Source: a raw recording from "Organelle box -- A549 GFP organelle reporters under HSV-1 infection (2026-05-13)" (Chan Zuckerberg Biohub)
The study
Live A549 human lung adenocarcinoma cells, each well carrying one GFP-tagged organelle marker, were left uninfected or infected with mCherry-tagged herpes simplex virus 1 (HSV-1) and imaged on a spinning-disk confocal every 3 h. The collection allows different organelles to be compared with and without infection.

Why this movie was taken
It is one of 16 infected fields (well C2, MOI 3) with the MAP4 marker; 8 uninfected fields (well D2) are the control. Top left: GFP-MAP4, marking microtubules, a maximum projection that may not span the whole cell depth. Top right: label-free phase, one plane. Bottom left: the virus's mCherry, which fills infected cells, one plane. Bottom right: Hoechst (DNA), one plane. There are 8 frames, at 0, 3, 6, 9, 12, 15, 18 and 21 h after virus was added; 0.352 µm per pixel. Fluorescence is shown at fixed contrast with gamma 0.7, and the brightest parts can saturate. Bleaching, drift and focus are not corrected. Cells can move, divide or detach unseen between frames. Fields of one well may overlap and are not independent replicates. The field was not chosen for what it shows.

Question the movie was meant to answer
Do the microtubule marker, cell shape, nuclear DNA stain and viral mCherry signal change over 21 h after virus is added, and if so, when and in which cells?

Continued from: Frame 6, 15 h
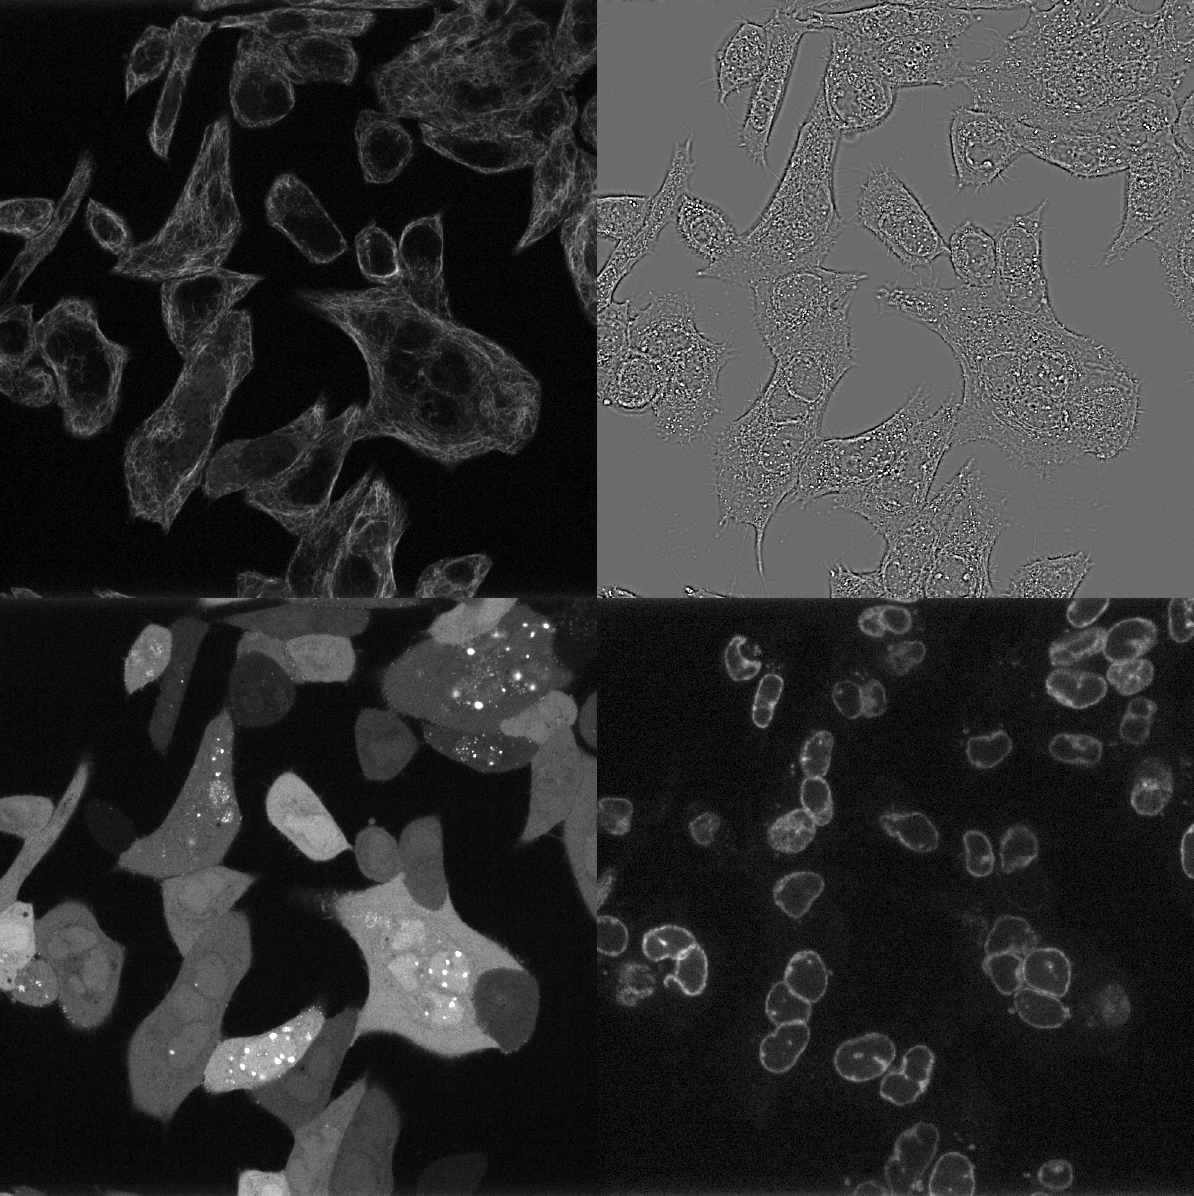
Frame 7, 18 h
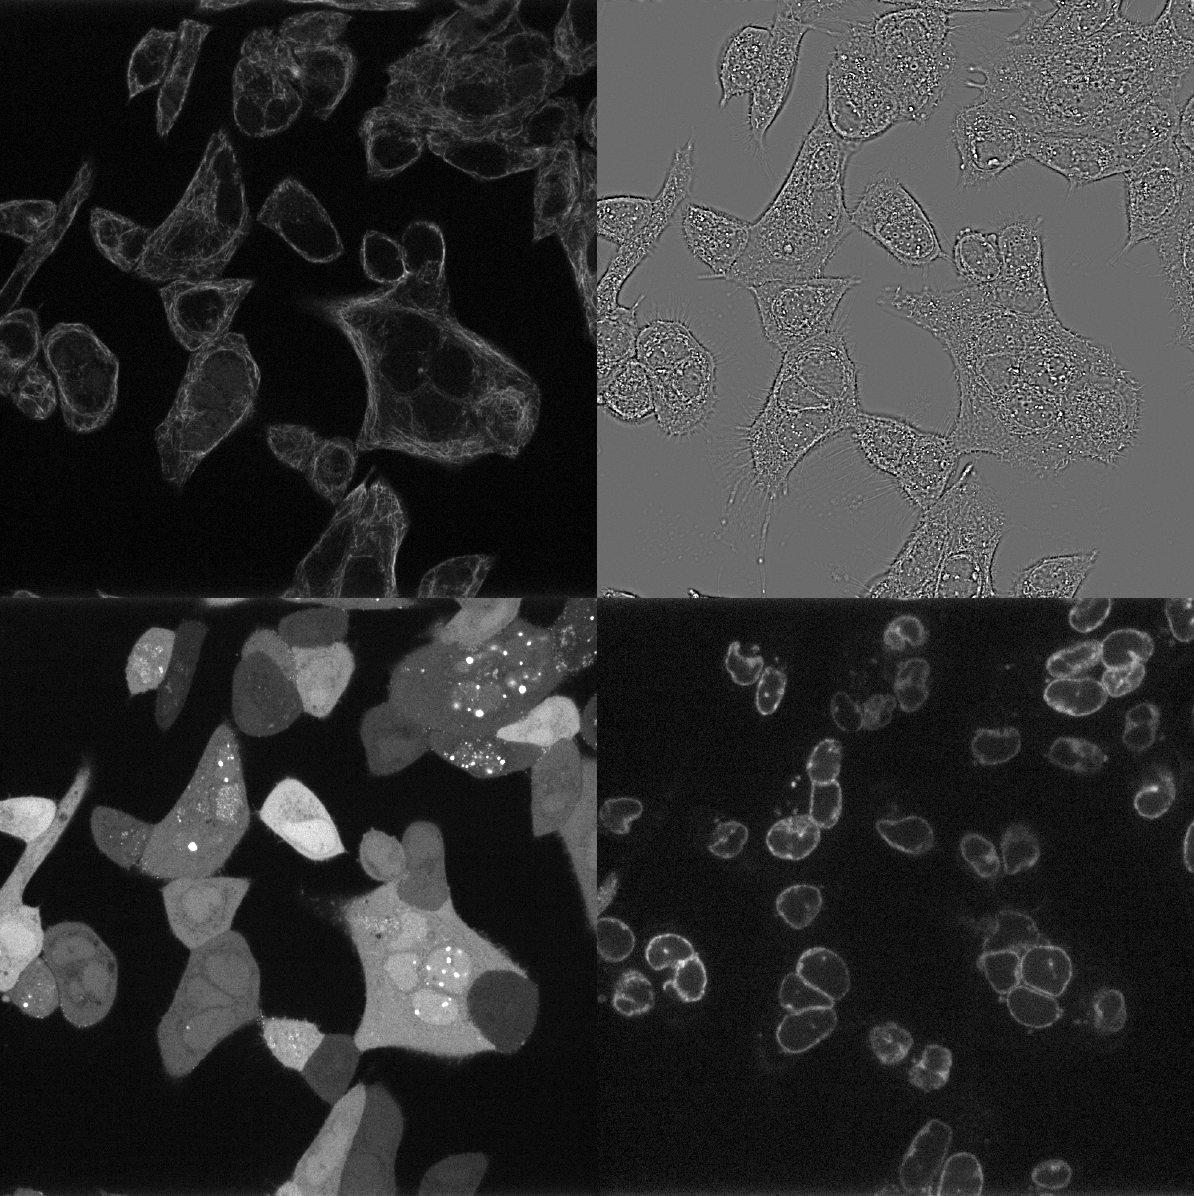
Contraction now joins microtubule loss in late-infected cells, which shrink while staying attached. The bright, focus-filled cell has shrunk to less than half its area, from about 570 to 245 µm², its nucleus is smaller, and its large mCherry foci have given way to fine puncta, though a focal shift could contribute. Its dimmer neighbour contracts too, so reporter level does not set the response. The spindle-oval fused cell shortens, leaving retraction fibres, while its three nuclei press together, and the cell with a lobed double nucleus at the left edge draws in by about a quarter.

The first syncytium loses more central MAP4 filaments but keeps marginal bundles and stays spread, and its mCherry has held level since 12 h; contraction therefore does not simply follow filament loss. Its neighbour remains separate, though its Hoechst rim is clearer.

The small, nearly dark cell beside the upper-left fused cell is now clearly positive, with puncta near their contact. This late onset fits cell-to-cell spread, which HSV-1 is known to use, but delayed expression is equally possible. Their different mCherry levels argue against fusion.

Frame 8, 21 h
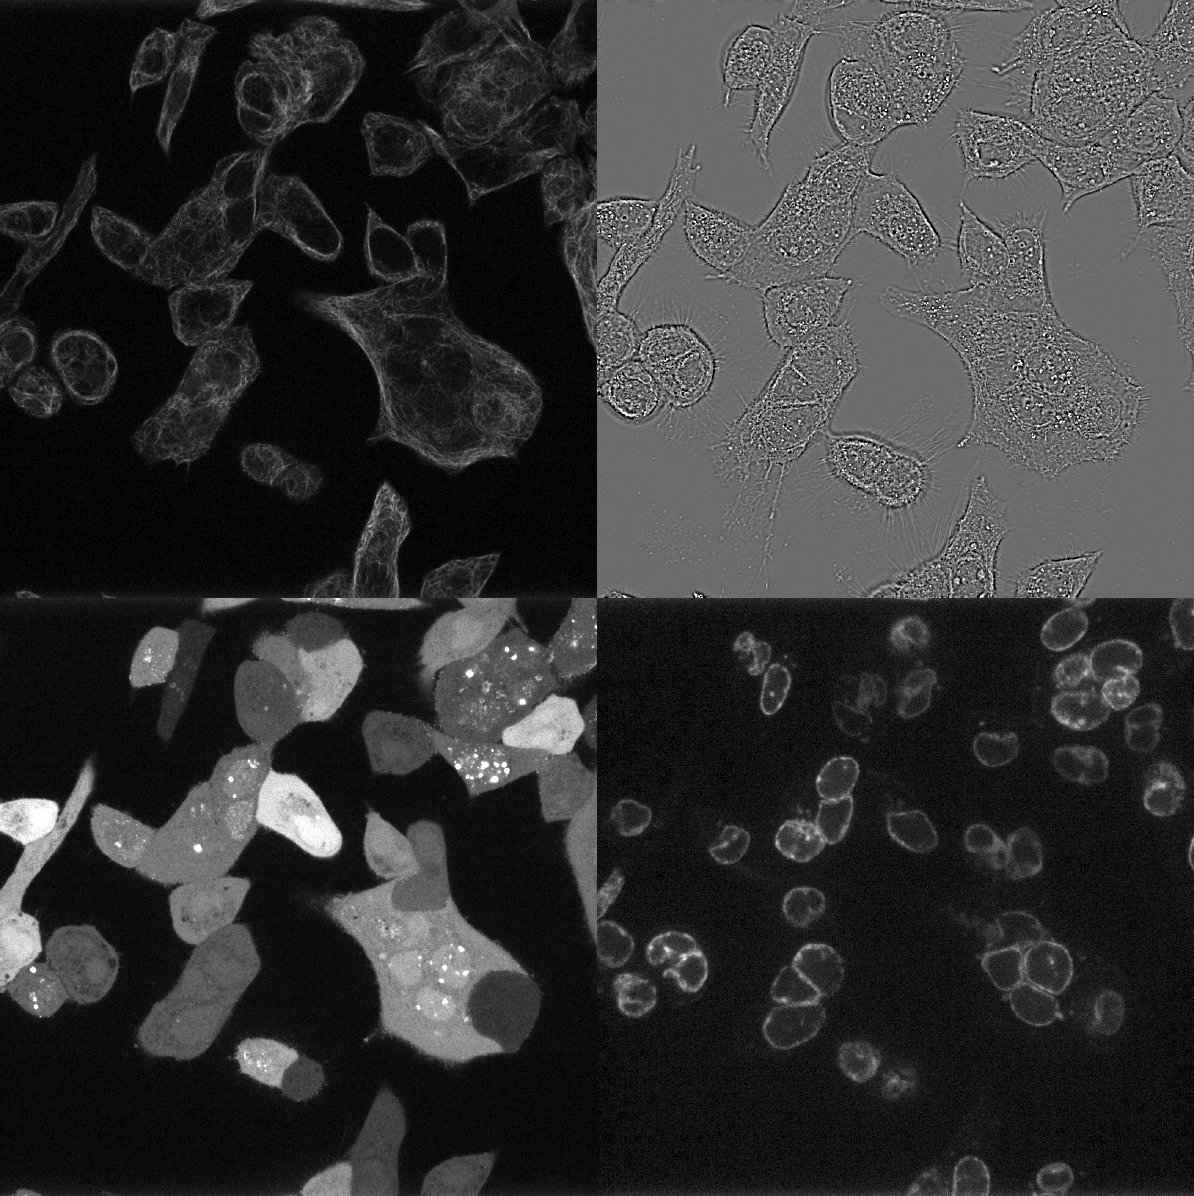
Late infection is now loosening the attachments of some cells, while viral expression has levelled off in the early starters and still climbs in the late ones. mCherry barely changes in the first syncytium, the spindle-oval cell and the punctate cell, but it roughly doubles in the small late cell beside the upper-left fused cell. The contracted, punctate cell and its dim neighbour round up together and pull away from the first syncytium and the cells below, leaving a halo of retraction fibres; the neighbour's DNA looks dim and irregular, perhaps from damage or a focal shift. The cell with the double nucleus at the left edge also rounds to less than half its 15 h area. The upper-right syncytium draws in around tightly packed nuclei, curling its MAP4 mesh and opening gaps to adjoining cells. Loosening is not universal: the small round cell above the first syncytium becomes pointed, and the bright central cell comes into contact with the upper-left fused cell.

The spindle-oval fused cell again shows a fine MAP4 mesh across its nuclei, so its central filament loss at 15 h was at least partly reversible or due to sampling depth.

The first syncytium stays spread and its dim neighbour remains unfused, despite hours of contact. Most cells remain attached, so infection here ends in remodelling and partial contraction, without visible mass lysis; uninfected fields instead close into flat, dividing sheets.

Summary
HSV-1 uses the host nucleus to express and copy its genome, and its products then remodel the rest of the cell. At 0 h the cells had filamentous MAP4 arrays, textured chromatin and no mCherry. Two cells were faintly positive at 3 h. By 6 h one had probably fused with neighbours into a four-nucleus syncytium whose nuclei were already hollowing, other cells began expressing, and islands opened, including cells without detectable mCherry. By 9 h many nuclei had hollow Hoechst rims, consistent with replication compartments displacing chromatin, mCherry foci had formed inside some nuclei, and at least two more fusions seemed likely. By 12 h nearly every cell was positive. From 15 h several cells lost central MAP4 filaments, although one later showed a mesh again. From 18 to 21 h some cells contracted and pulled apart, leaving retraction fibres. The first syncytium stayed spread, and no mass lysis was visible. Timing varied widely between cells, probably reflecting different viral doses or cell states, with later spread also possible.

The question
Yes; all four readouts change, and three uninfected fields do not show these changes. mCherry is absent at 0 h, in two cells at 3 h, in several at 6 h and in nearly all by 12 h; it then levels off in the first syncytium but still rises in late starters at 21 h. It stays at background in uninfected cells. Hoechst turns from textured to rim-like, first in a few positive cells at 6 h, in many by 9 h and in most by 12 to 15 h; uninfected nuclei stay textured and some divide. Overall Hoechst dimming occurs in both and is not a viral sign. MAP4 thins centrally in the first syncytium from 9 h and in some other cells at 15 h, but filaments persist to 21 h. Its mean brightness over cells falls by 47% here and by 42 and 57% in two other infected fields, against 7 to 17% in the uninfected ones, so bleaching alone does not explain it. Cells retract mainly between 3 and 9 h, partly before detectable mCherry, and some contract again at 18 to 21 h; MAP4-covered area drops from 65% at 3 h to 40%, whereas uninfected fields expand to 80 to 100%. The other two infected fields also fail to expand. Infection is therefore the likeliest cause, though each condition is a single well.

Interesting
1. The first syncytium's neighbour stayed unmixed from 6 to 21 h: it turned positive itself but held only about a tenth to a quarter of the syncytium's mCherry. It may lack a fusion receptor or competent contact, or lie at another height. The lack of mixing is clear; its cause is not. Z-stacks, membrane dye and receptor staining would test this.

2. Some nuclei were hollow while mCherry was still faint (9 h), and cells retracted at 6 h with none detectable, so reporter brightness may lag behind or poorly predict infection. I am moderately confident, since single-plane Hoechst can mislead. Staining for ICP8 and labelling new DNA with EdC, alongside reporter imaging, would test this.

3. Bright nuclear foci do not simply follow mCherry level: the isolated central cell is very bright at 15 and 21 h without large foci, while the dimmer upper-right syncytium has many. Foci could mark assembly sites, with cells at different stages, or reporter aggregates; some fluorescent tags on the HSV-1 capsid protein VP26 do aggregate in nuclei, often without capsids [PMC3432071], but the record does not say what this mCherry is attached to. The mismatch is fairly secure, its meaning a guess. Capsid staining, electron microscopy and a differently tagged virus would help.

4. Filaments thinned and partly persisted, whereas HSV-1's ICP0 dispersed microtubules outright in Vero cells [PMC2882321]. A549 cells may differ, or MAP4-rich microtubules may resist. Tubulin staining would separate lost polymer from lost MAP4.

